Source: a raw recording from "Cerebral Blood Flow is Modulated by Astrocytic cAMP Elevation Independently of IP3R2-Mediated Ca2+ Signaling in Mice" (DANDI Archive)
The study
Astrocytes wrap the brain's blood vessels. The authors ask whether a rise in astrocyte cAMP changes vessel diameter, and whether that needs calcium release through IP3 receptor type 2. bPAC, a bacterial enzyme that makes cAMP under blue light, is expressed in mouse cortical astrocytes by AAV.

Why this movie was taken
It is one of several recordings that image cAMP and calcium together in bPAC mice given blue light. Male C57BL/6j mouse, 11 weeks, somatosensory cortex, two-photon (980 nm), one field in two channels. Left: Pink Flamindo, brighter when astrocyte cAMP rises. Right: GCaMP, brighter when astrocyte calcium rises. No structures are labelled; whether the mouse was awake is not stated. The clip is stored frames 1-150 of 200, resized and smoothed, with fixed contrast set separately per panel. Each 'second' of the 0-149 clock is one frame; the true interval and scale are unknown. Both channels go dark at 31 to 32, probably detector shielding during the blue pulse, whose time is not stored. Flickering grain and fine ripples are detector noise. Motion and bleaching are uncorrected. The recording was not chosen for its content and may be uneventful.

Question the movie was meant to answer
Do astrocyte cAMP and calcium signals change after blue light, and if so where and when?

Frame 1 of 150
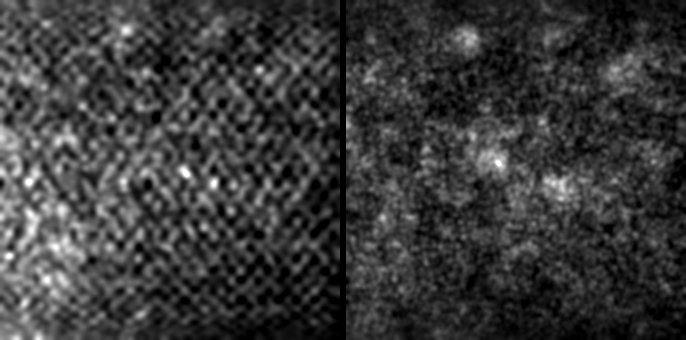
Astrocytes fill this patch of somatosensory cortex with fine, bushy processes that contact synapses and wrap blood vessels as endfeet. Two messengers operate inside them. Adenylyl cyclases, normally driven by Gs-coupled receptors such as those for noradrenaline or adenosine, make cAMP, which acts through PKA and Epac until phosphodiesterases degrade it. Calcium rises when Gq-coupled receptors generate IP3 and open IP3R2 channels on the ER, or when it enters across the plasma membrane. bPAC bypasses the receptors, so blue light should raise cAMP directly and test whether calcium follows.

The cells are presumably near baseline here, before the shielded interval. GCaMP reports a low, diffuse signal, consistent with overlapping fine processes, with a few brighter compact patches that are probably somata or thick branches. These patches could hold more calcium or simply more sensor, and a single frame cannot separate the two. Pink Flamindo is dim and mostly noise, as expected if resting cAMP is low; it resolves no convincing cell outlines, and its broad brightening along one side of the field may reflect uneven expression or illumination rather than a cAMP gradient. No vessel or endfoot can be identified with confidence.

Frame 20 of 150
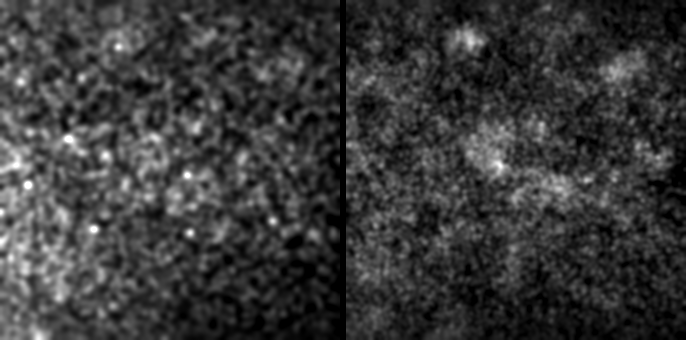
The astrocytes appear to stay at rest: neither messenger shows a sustained rise or a spreading wave before the shielded interval. GCaMP keeps its brighter patches in the same places. The two central ones look more diffuse now, but they change by about as much between neighbouring frames, so this is not a clear calcium event. Their persistence weakens the idea that the first frame caught brief transients and favours lasting features, probably somata or thick branches rich in sensor, though steadily higher calcium remains possible.

Pink Flamindo shows no progressive brightening, so the 980 nm scanning laser is not visibly driving bPAC, although a small cAMP drift could hide in this noise. A few tiny bright points do recur at the same spots, so not all the grain is random. They are probably sensor aggregates or autofluorescent granules such as lipofuscin, rather than local cAMP signals. This quiet stretch is the reference for later changes.

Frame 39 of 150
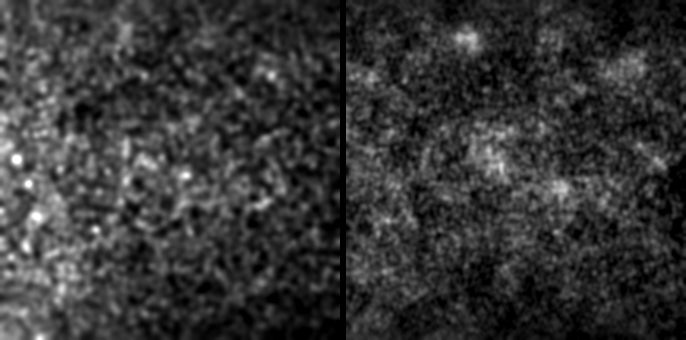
The astrocytes stay at rest through a single dark frame, 32, in which both detectors are shielded. GCaMP and Pink Flamindo are back at their resting levels at 33 and neither rises by 39, so no messenger response follows this gap. Pink Flamindo remains dim and grainy with no cell outlines. The points that stand out near one edge are mostly sites that were already bright, so they do not mark new cAMP microdomains. GCaMP keeps the same patches; the central one is brighter and more compact just after the gap, then diffuse again, but it varied as much beforehand.

Whether blue light was delivered here is doubtful. In companion recordings of the experiment, nearly all with a gap of two dark frames, calcium rises within a few frames of it, so a one-frame closure without light is at least as likely. If bPAC was activated, cAMP should climb within seconds as synthesis outpaces phosphodiesterase breakdown, and the cells would then have failed to respond, through low expression, a weak dose or a rise too small for this sensor. Without a detected cAMP rise, this quiet stretch cannot test whether cAMP drives calcium.

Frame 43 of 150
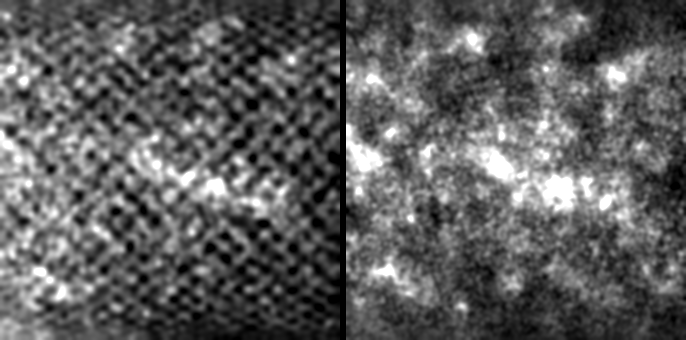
The astrocytes raise calcium across the whole field in the first visible frame after a second shielded interval, two fully dark frames at 41 and 42. GCaMP was resting at frame 40; at 43 its mean brightness has about doubled, the two central patches, probably somata with thick branches, are near saturation, and even the dim territory between cells has brightened. The onset lies in the dark frames, so spread from one cell cannot be excluded. Reopening the detectors does not explain the flash, since the gap at frame 32 produced none, and the fixed Pink Flamindo points stay within about a pixel, arguing against sideways movement.

The blue pulse therefore probably fell at 41 to 42: the gap matches those of companion recordings, and in three of four of these calcium is also up in the first visible frame. Pink Flamindo's mean rises by about a third, most in a central band matching GCaMP. cAMP may be rising in these cells, but GCaMP bleed-through would give the same pattern.

Fast release driven by bPAC-made cAMP is possible; in cultured astrocytes a light-driven β2-adrenergic receptor also raises calcium, perhaps through Epac and phospholipase C [PMC4169180]. Light or startle acting through noradrenaline, Gq and IP3R2 would look similar, so the cause stays open.

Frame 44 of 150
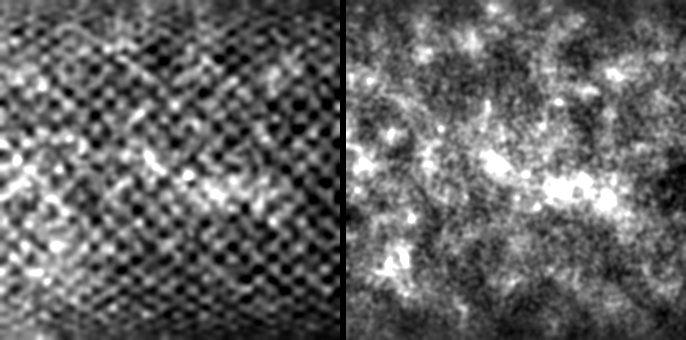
The astrocytes' calcium is still climbing overall, with mean GCaMP about a tenth higher than one frame earlier, but sites no longer change in step. The lower-corner patch, a patch at the top margin that was barely lit at 43, and the spot beside the brightest central patch all gain, and that patch joins its neighbour in one elongated domain. Meanwhile the patch at the nearer edge and the lasting upper patches start to weaken. Probably each cell, or each branch, balances ER release against SERCA reuptake on its own schedule, perhaps with calcium spreading into adjoining branches. The fixed Pink Flamindo points stay put, so a sideways tissue shift does not explain the reshuffling, and there is no travelling wavefront.

Pink Flamindo also gains a little, across the whole field as well as in the band beneath the brightest GCaMP domain, while its fine spots rearrange like noise. The rise keeps pace with GCaMP and has its shape, so bleed-through explains most of it as well as cAMP does. A cAMP rise outlasting the calcium signal would help separate them.

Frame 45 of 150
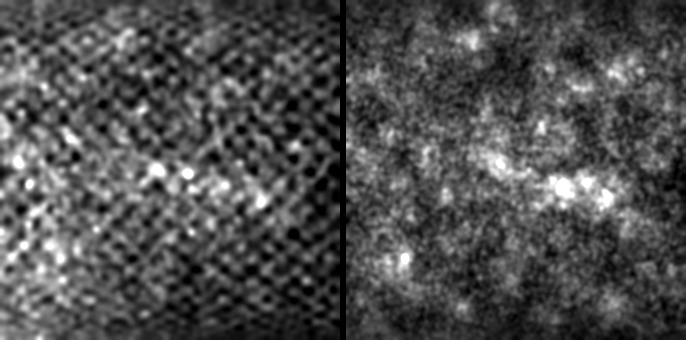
The astrocytes' calcium signal weakens over the whole field, with GCaMP losing about half of its rise in one frame, suggesting that removal by SERCA and plasma-membrane pumps now outpaces calcium entry to the cytosol. The nearer edge falls furthest, the lower-corner patch shrinks to a small bright core, and the brightest central patch holds most of its signal. The fixed Pink Flamindo points remain in place and visible, so tissue moving sideways out of the patches is unlikely. The elongated domain breaks back into separate spots, which weakens my suggestion that calcium was spreading into adjoining branches; these are probably distinct branches or somata that briefly blurred together.

Pink Flamindo falls too, keeping spots along that central line mostly where GCaMP is still bright, so bleed-through remains possible. It retains slightly more of its rise than GCaMP does, as cAMP outlasting calcium would produce, but the difference is small in one noisy frame. The bright point at the nearer edge was there before the rise and is no evidence for it.

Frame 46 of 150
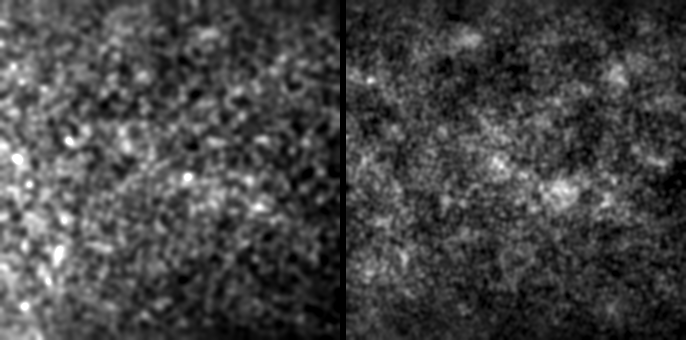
The astrocytes' calcium is now close to rest, with GCaMP keeping less than a fifth of its rise: the lower-corner patch has almost gone, the spots beside the brightest central patch have dimmed, and only that patch and its central neighbour still stand out. Removal by SERCA and plasma-membrane pumps, once release slows, would explain this, and the surviving patches were already bright before the rise. The fixed Pink Flamindo points remain visible and in place throughout, which makes a passing tissue shift an unlikely cause.

Pink Flamindo loses the sharp central line along with GCaMP, as bleed-through would, yet it still holds nearly half of its rise. The excess is spread across the field rather than confined to GCaMP's bright sites, and is larger than bleed-through of the remaining calcium signal should give. This favours a cAMP component that decays more slowly than calcium, as continuing bPAC activity would produce: in other work bPAC's activity declines after a flash with a time constant near 10 s [PMC8522238]. One frame in this noise is not proof.

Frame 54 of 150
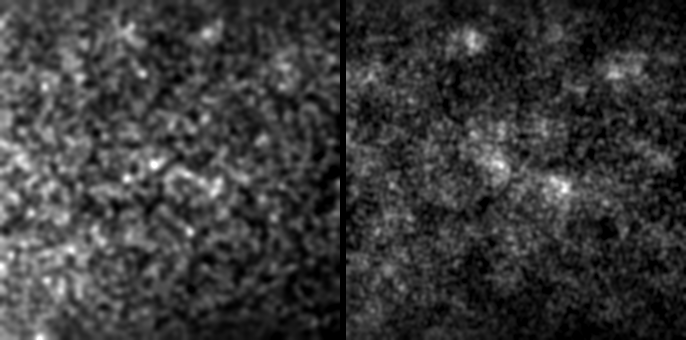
The astrocytes' calcium falls back to its resting pattern by about frame 48, so the rise was brief and did not become a plateau. GCaMP's diffuse haze thins, especially around the lower-corner patch, as expected if pumps have cleared calcium from the fine processes. The two central patches and those toward the top persist and wax and wane, brighter at frame 47, weaker by 53 and partly recovered at 54, close to their usual flicker, so I would not call it a second release. Their persistence fits sensor-rich somata or thick branches.

Pink Flamindo does not return with GCaMP. Its mean stays about 7% above the level before the two-frame gap all the way to frame 54, over most of the field and without cell outlines. GCaMP is already at rest, so its bleed-through cannot supply this. A small, lingering cAMP rise fits, with phosphodiesterases clearing it more slowly than pumps clear calcium, although the sensor's own recovery after blue light or slow baseline drift could add to it. The sharp points near the brighter edge come and go and say nothing about cAMP.

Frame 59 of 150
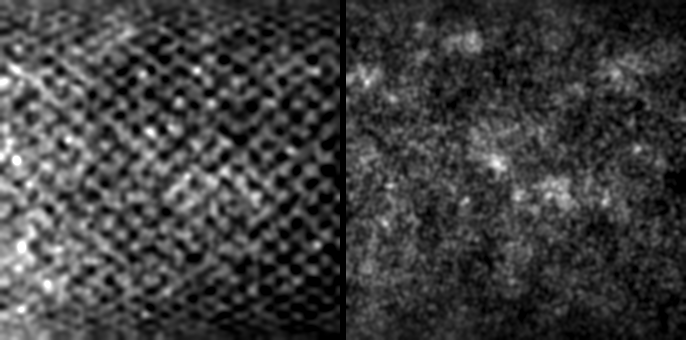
The astrocytes stay near their resting calcium pattern, with no second shared release, but a few sites now show small local rises. A patch at the edge on Pink Flamindo's brighter side brightens at frame 57, nearly fades at 58 and returns more diffusely at 59, each time about four times its usual frame-to-frame variation. The central patch that led the earlier rise is also somewhat brighter at 57 and 58. Brief release in single processes, which astrocytes often show, is the likeliest reading; noise seldom returns to the same place so strongly. GCaMP otherwise keeps the central pair and upper patches as before.

Pink Flamindo's mean is still about 7% above its level before the two-frame gap, though it dips to that level at 58, and the strengthening lattice, which is detector noise, makes small changes harder to judge. A small cAMP rise that is slow to clear remains plausible. One sharp point near its brighter edge holds position from frame 56 to 59 without a clear GCaMP counterpart, so it is probably an aggregate or granule.

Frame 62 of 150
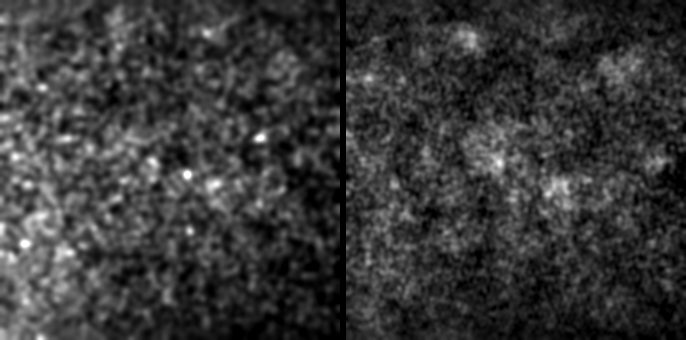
One astrocyte site briefly gains calcium while the rest of the field stays near rest. The central patch that led the earlier rise becomes compact and clearly brighter at frames 60 and 61, more than four times its usual variation, and is back by 62; the patch at the edge on Pink Flamindo's brighter side, still bright at 60, fades by 61. Release confined to one or two branches would explain this, following the local flickers just before, and there is no renewed shared release. The other central patch and the upper ones stay in place.

Pink Flamindo's mean slips back at frame 62 to about its level before the two-frame gap, so the excess that outlasted calcium appears to have ended. That is what phosphodiesterases clearing a small cAMP rise would give, but a slow drift of the baseline could do the same. No astrocyte outlines emerge as the detector lattice weakens. Of the points standing out at 62, one lies between the central GCaMP patches while others have no clear counterpart. The sharp point I followed earlier dims a little at 62 but keeps its place, as a fixed aggregate would.

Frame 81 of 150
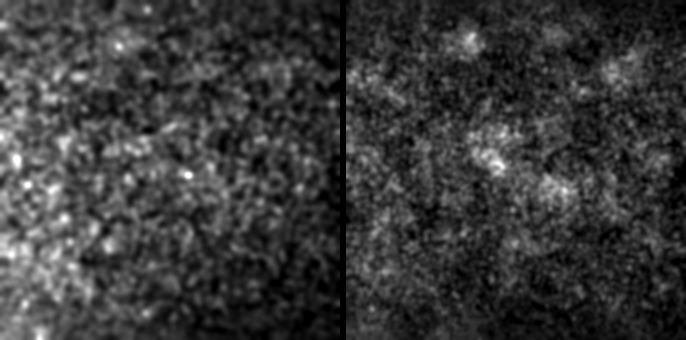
The astrocytes stay near rest, with no second shared calcium rise. GCaMP keeps the two central patches and the upper ones in place. The larger central patch shrinks to a small core around frame 71, turns diffuse by 78 and is brighter at 81, while the patch near the edge on Pink Flamindo's dimmer side fades. Each change falls within earlier flicker, so local release in single branches is possible but not shown.

Pink Flamindo shows no lasting cAMP rise, though the lattice at frames 75 to 78 could hide a small one. One point between the central GCaMP patches recurs in the same place in most sampled frames from 62 to 81, probably an aggregate or granule rather than a cAMP microdomain.

In other work, bPAC switches off within tens of seconds after light ends, and phosphodiesterases then clear cAMP. A late build-up therefore becomes less likely as time passes, but the unknown frame interval prevents ruling it out.

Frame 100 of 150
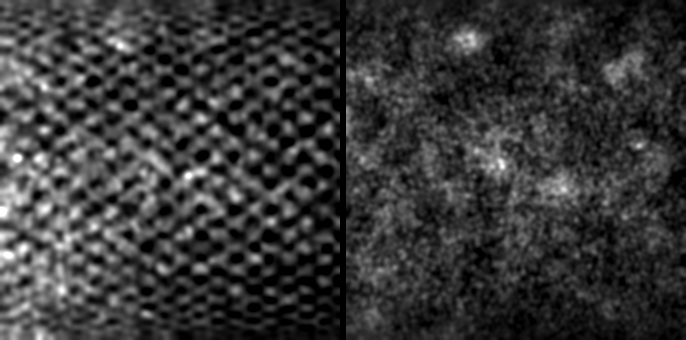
The astrocytes stay near rest, with no second shared calcium release and no convincing late cAMP build-up. GCaMP keeps the central pair and the upper patches in place, with only the usual flicker. The patch near the edge on Pink Flamindo's dimmer side, which had faded by frame 81, is back at 84 and remains faintly visible to 100, so that fading was a fluctuation rather than lasting calcium loss.

In Pink Flamindo, the point between the central GCaMP patches holds its place throughout, and another near the brighter edge recurs in most sampled frames. cAMP diffuses readily through cytosol, so such tiny fixed points are more probably sensor aggregates or autofluorescent granules than cAMP pools. The strong lattice at frames 97 to 100 is detector noise, not a cAMP rise. The field's mean drifts up by a few percent around frames 88 to 92 and settles again, without a calcium change or any gain in the central band. Such drift argues against large, late cAMP synthesis, but it also shows that the small excess after the calcium rise, only somewhat larger, must be read with caution.

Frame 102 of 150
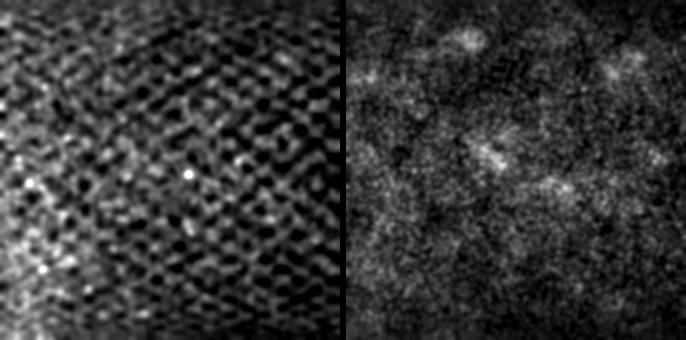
The astrocytes stay at rest in both messengers over these two frames. GCaMP keeps the central pair and the upper patches in place. The larger central patch tightens into a short streak at frame 102, as a sensor-rich thick branch might look, but one frame of sharpening is within earlier flicker and does not show local calcium release.

Pink Flamindo loses much of its lattice by frame 102, yet no cell outlines or broad cAMP rise appear beneath it. The point between the central GCaMP patches stands out more clearly in the same spot, probably because the overlying detector noise has eased, which fits a fixed aggregate or granule. The recurring point near the brighter edge is strong at 100 and 101 and dims at 102 without leaving its place, while a second point close by stands out. Since the central point does not move, a shared tissue shift is an unlikely explanation, and noise over two fixed granules accounts for both changes.

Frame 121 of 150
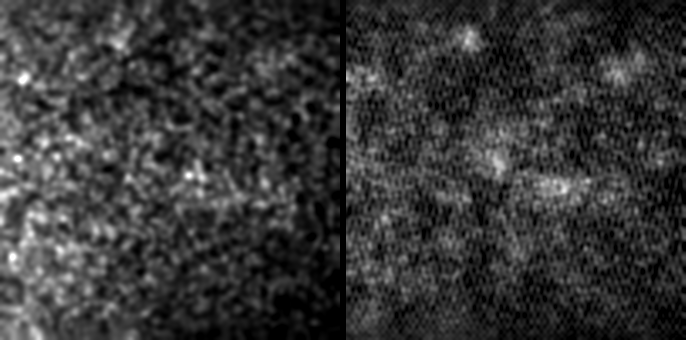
The astrocytes stay near rest, with no second shared calcium rise and no late cAMP build-up. GCaMP keeps the central pair and the upper patches in place. The smaller central patch looks broader and brighter at frames 118 to 121, but it fluctuated similarly before and detector ripple has strengthened, so local calcium release is not shown.

With the lattice mostly gone, Pink Flamindo shows faint, soft brightening over GCaMP's smaller central patch and the upper patches, clearest at frame 121. GCaMP is not surging, so this probably reflects shared cell structure: both sensors in the same somata or thick branches, or steady GCaMP bleed-through. Neither would require raised cAMP. The field's mean has slipped about a tenth below its starting level, as slow bleaching would cause, so a small cAMP rise would now be harder to see.

The point near Pink Flamindo's brighter edge that dimmed at frame 102 is strong again by 105 and recurs to 121, while its neighbour waxes and wanes separately, supporting fixed granules or aggregates seen through noise.

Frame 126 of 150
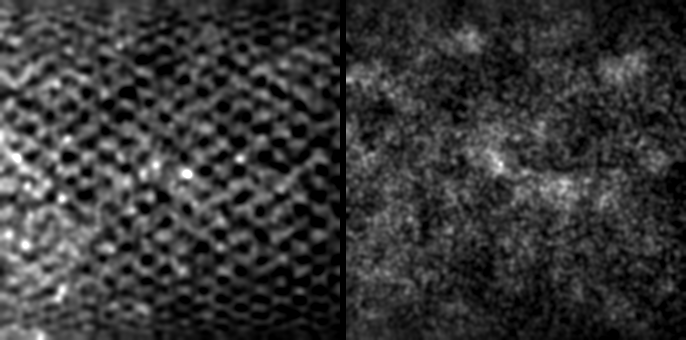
The astrocytes stay near rest, with no second shared calcium release and no late cAMP build-up. GCaMP keeps the central pair and the upper patches in place. As its ripple eases, a faint bridge appears between the central patches, clearest at frames 123 and 126. This could be a process joining them, or two branches of one cell, but it is too close to the noise to trace, and it does not show calcium passing between them.

In Pink Flamindo, the soft brightening over one upper GCaMP patch lasts to about frame 123, then disappears under the lattice that builds from 124 to 126. That lattice is detector noise, so the loss says nothing about cAMP clearance. The point between the central patches is sharp at 122 and 123, dims under the lattice at 125 and is strong again at 126, always in place. Noise can therefore weaken even a feature that is probably a fixed granule or aggregate, and could equally hide a small cAMP change.

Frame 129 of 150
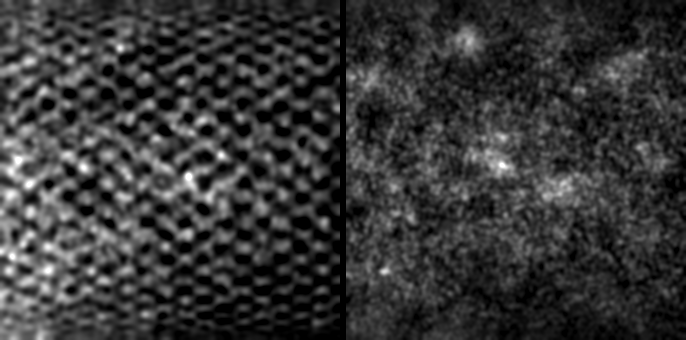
The astrocytes stay near rest in both messengers, with no second shared calcium release and no sign of late cAMP accumulation. GCaMP keeps the central pair and the upper patches in place. The faint bridge between the central patches is hard to see from frame 127 and a gap separates them at 128 and 129, which weakens my suggestion of a joining process. A tiny GCaMP point appears near the lower corner on Pink Flamindo's brighter side at 129. A calcium microdomain in a fine process could look like this, but a single frame cannot distinguish it from noise.

In Pink Flamindo, a curved bright streak near the brighter edge at frame 128 is gone by 129. It is probably detector lattice adding to that side's higher background, not a cAMP pulse. The point between the central GCaMP patches persists through all four frames, further supporting a fixed granule or aggregate.

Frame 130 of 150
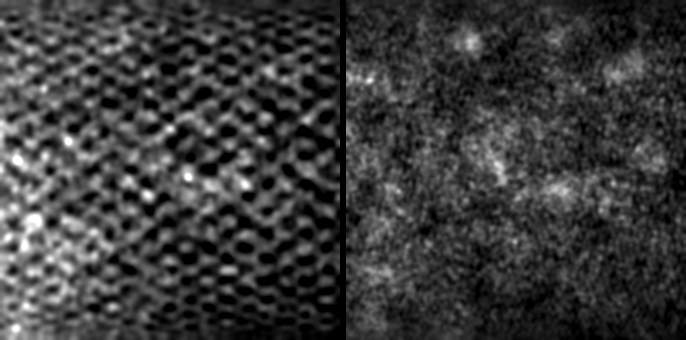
The astrocytes may be starting to raise calcium again. In this single step GCaMP's mean edges about two standard deviations above its resting scatter, and the tiny point near the lower corner gives way to a broader, modest brightening at the same site. That is what a process might look like as calcium spreads within it, so my suggestion of a calcium microdomain there keeps some support, although one frame is close to the noise. The central pair and the upper patches do not brighten. The larger central patch stretches into a short streak like the one at frame 102, which fits a sensor-rich thick branch better than fresh release.

Pink Flamindo brightens in a small cluster near its brighter edge, but GCaMP shows no distinct patch there. Other points appear and vanish within the strong detector lattice, so this is not evidence of local cAMP synthesis. The point between the central GCaMP patches and another near the brighter edge hold their positions, still probably granules or aggregates.

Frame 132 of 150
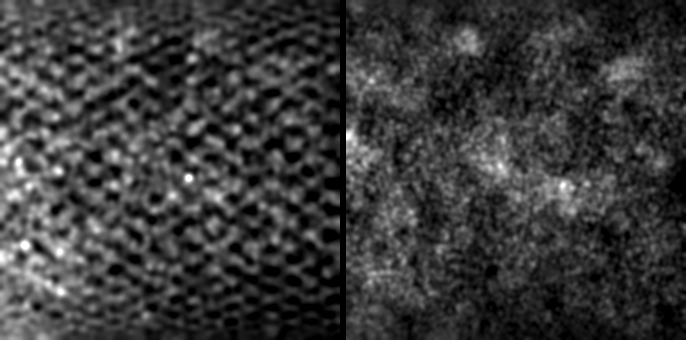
The astrocytes are raising calcium again, gently and in a few places, while the tissue makes a small movement. Mean GCaMP reaches about three standard deviations above its resting scatter at frame 132. A compact spot at the edge on Pink Flamindo's brighter side grows over both frames, and one central patch and the band beside it strengthen. Calcium release in a few branches would do this, and the build-up over successive frames makes noise an unlikely cause. The upper patches barely change, unlike the shared rise at frame 43. The faint band between the central patches returns, without showing calcium passing along it.

Both channels shift together by about 1% of the field's width at 131 and 132, including the fixed Pink Flamindo points, so the tissue itself moved. The animal may have moved, and arousal could then be driving the astrocytes through noradrenaline, but behaviour was not recorded here. So small a sideways shift cannot create new bright sites, though it could bring a change of focus.

Pink Flamindo shows no matching broad cAMP rise. The cluster near its brighter edge is gone by 131, confirming a fluctuation, and the edge point I followed is weak at 132 under the lattice.

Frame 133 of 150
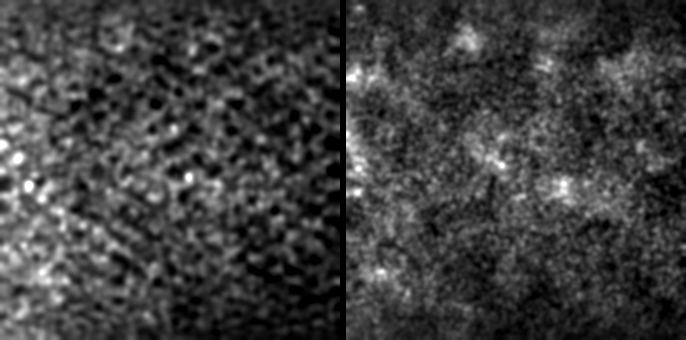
The astrocytes now undergo a second, weaker shared calcium rise. Mean GCaMP stands nearly nine standard deviations above rest, about a quarter of the first rise as displayed, and roughly two thirds of the field is brighter than usual. The patches along the edge on Pink Flamindo's brighter side lead, having begun at 131 to 132; the upper patches, a compact spot between them, the lower-corner site and the band beside the central pair follow. Many of these sites also lit at frame 43, so the same cells or branches are probably responding to a second shared input, this time without a shielded interval before it.

The small tissue shift of the preceding frames makes movement or arousal a plausible trigger: in awake mice, locomotion and startle raise calcium in nearly all cortical astrocytes in view through noradrenaline and α1 receptors [PMC9352348]. Some change of focus could add to the brightening, but the patches are already back near their usual positions.

Pink Flamindo rises only slightly, about as much as GCaMP bleed-through would give, and shows no broad cAMP rise. In other work a brief startle likewise raised astrocyte calcium without a detectable cAMP change [PMC6981284].

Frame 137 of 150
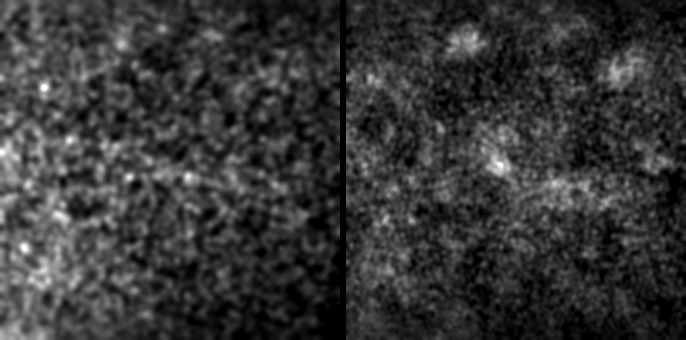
The astrocytes' second calcium rise decays over several frames. Mean GCaMP is still about five standard deviations above rest at 134, four at 135 and nearly three at 136, and reaches its resting level at 137, so with its first signs at 130 the event spans about seven frames. The distinct lower-corner spot and the compact spot between the upper patches fade most by 134, while the patch along the edge on Pink Flamindo's brighter side holds its peak to 134 and fades by 136. Uneven recovery of this kind fits branches clearing calcium at their own rates through SERCA and plasma-membrane pumps. The tissue is back in its usual position from 134 while the signal is still raised, so a sideways shift does not explain it. By 137 the larger central patch has a bright core while the smaller turns diffuse, within earlier flicker.

Pink Flamindo shows no broad cAMP rise although its lattice has eased, unlike the excess that outlasted the first calcium rise. Two points near its brighter edge largely hold position through frame 136 and one fades at 137. With the steady central point, they fit granules or aggregates better than confined cAMP pools.

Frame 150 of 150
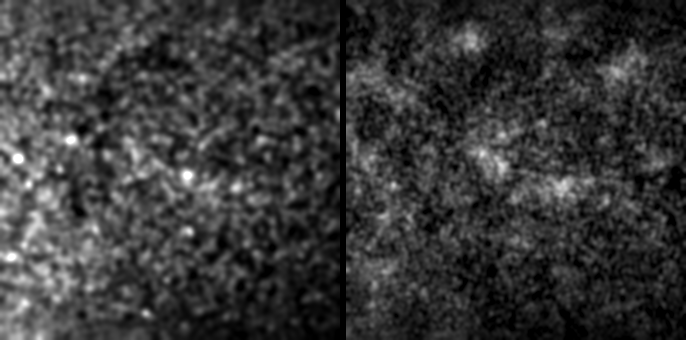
The astrocytes stay near rest to the end of the clip, with no further shared calcium release and no late cAMP build-up. GCaMP keeps the central pair and the upper patches in place. The larger central patch alternates between a bright core and a diffuse form, ending as a short streak, within earlier flicker.

Pink Flamindo brightens strongly at a few points near its brighter edge, but these dim and return at the same sites between frames 139 and 150, and the point between the central GCaMP patches also stays put. Such fixed points still fit aggregates or granules seen through noise better than cAMP pools, and no cell outlines emerge around them.

Overall, two shared calcium rises stand out: a large one present in the first frame after the two-frame gap at 41 to 42, probably the blue pulse, and a weaker one at 130 to 136 beginning with a small tissue movement. Only the first was followed by a Pink Flamindo excess that outlasted calcium, which a small bPAC-driven cAMP rise would explain, though drift and bleed-through leave this uncertain.

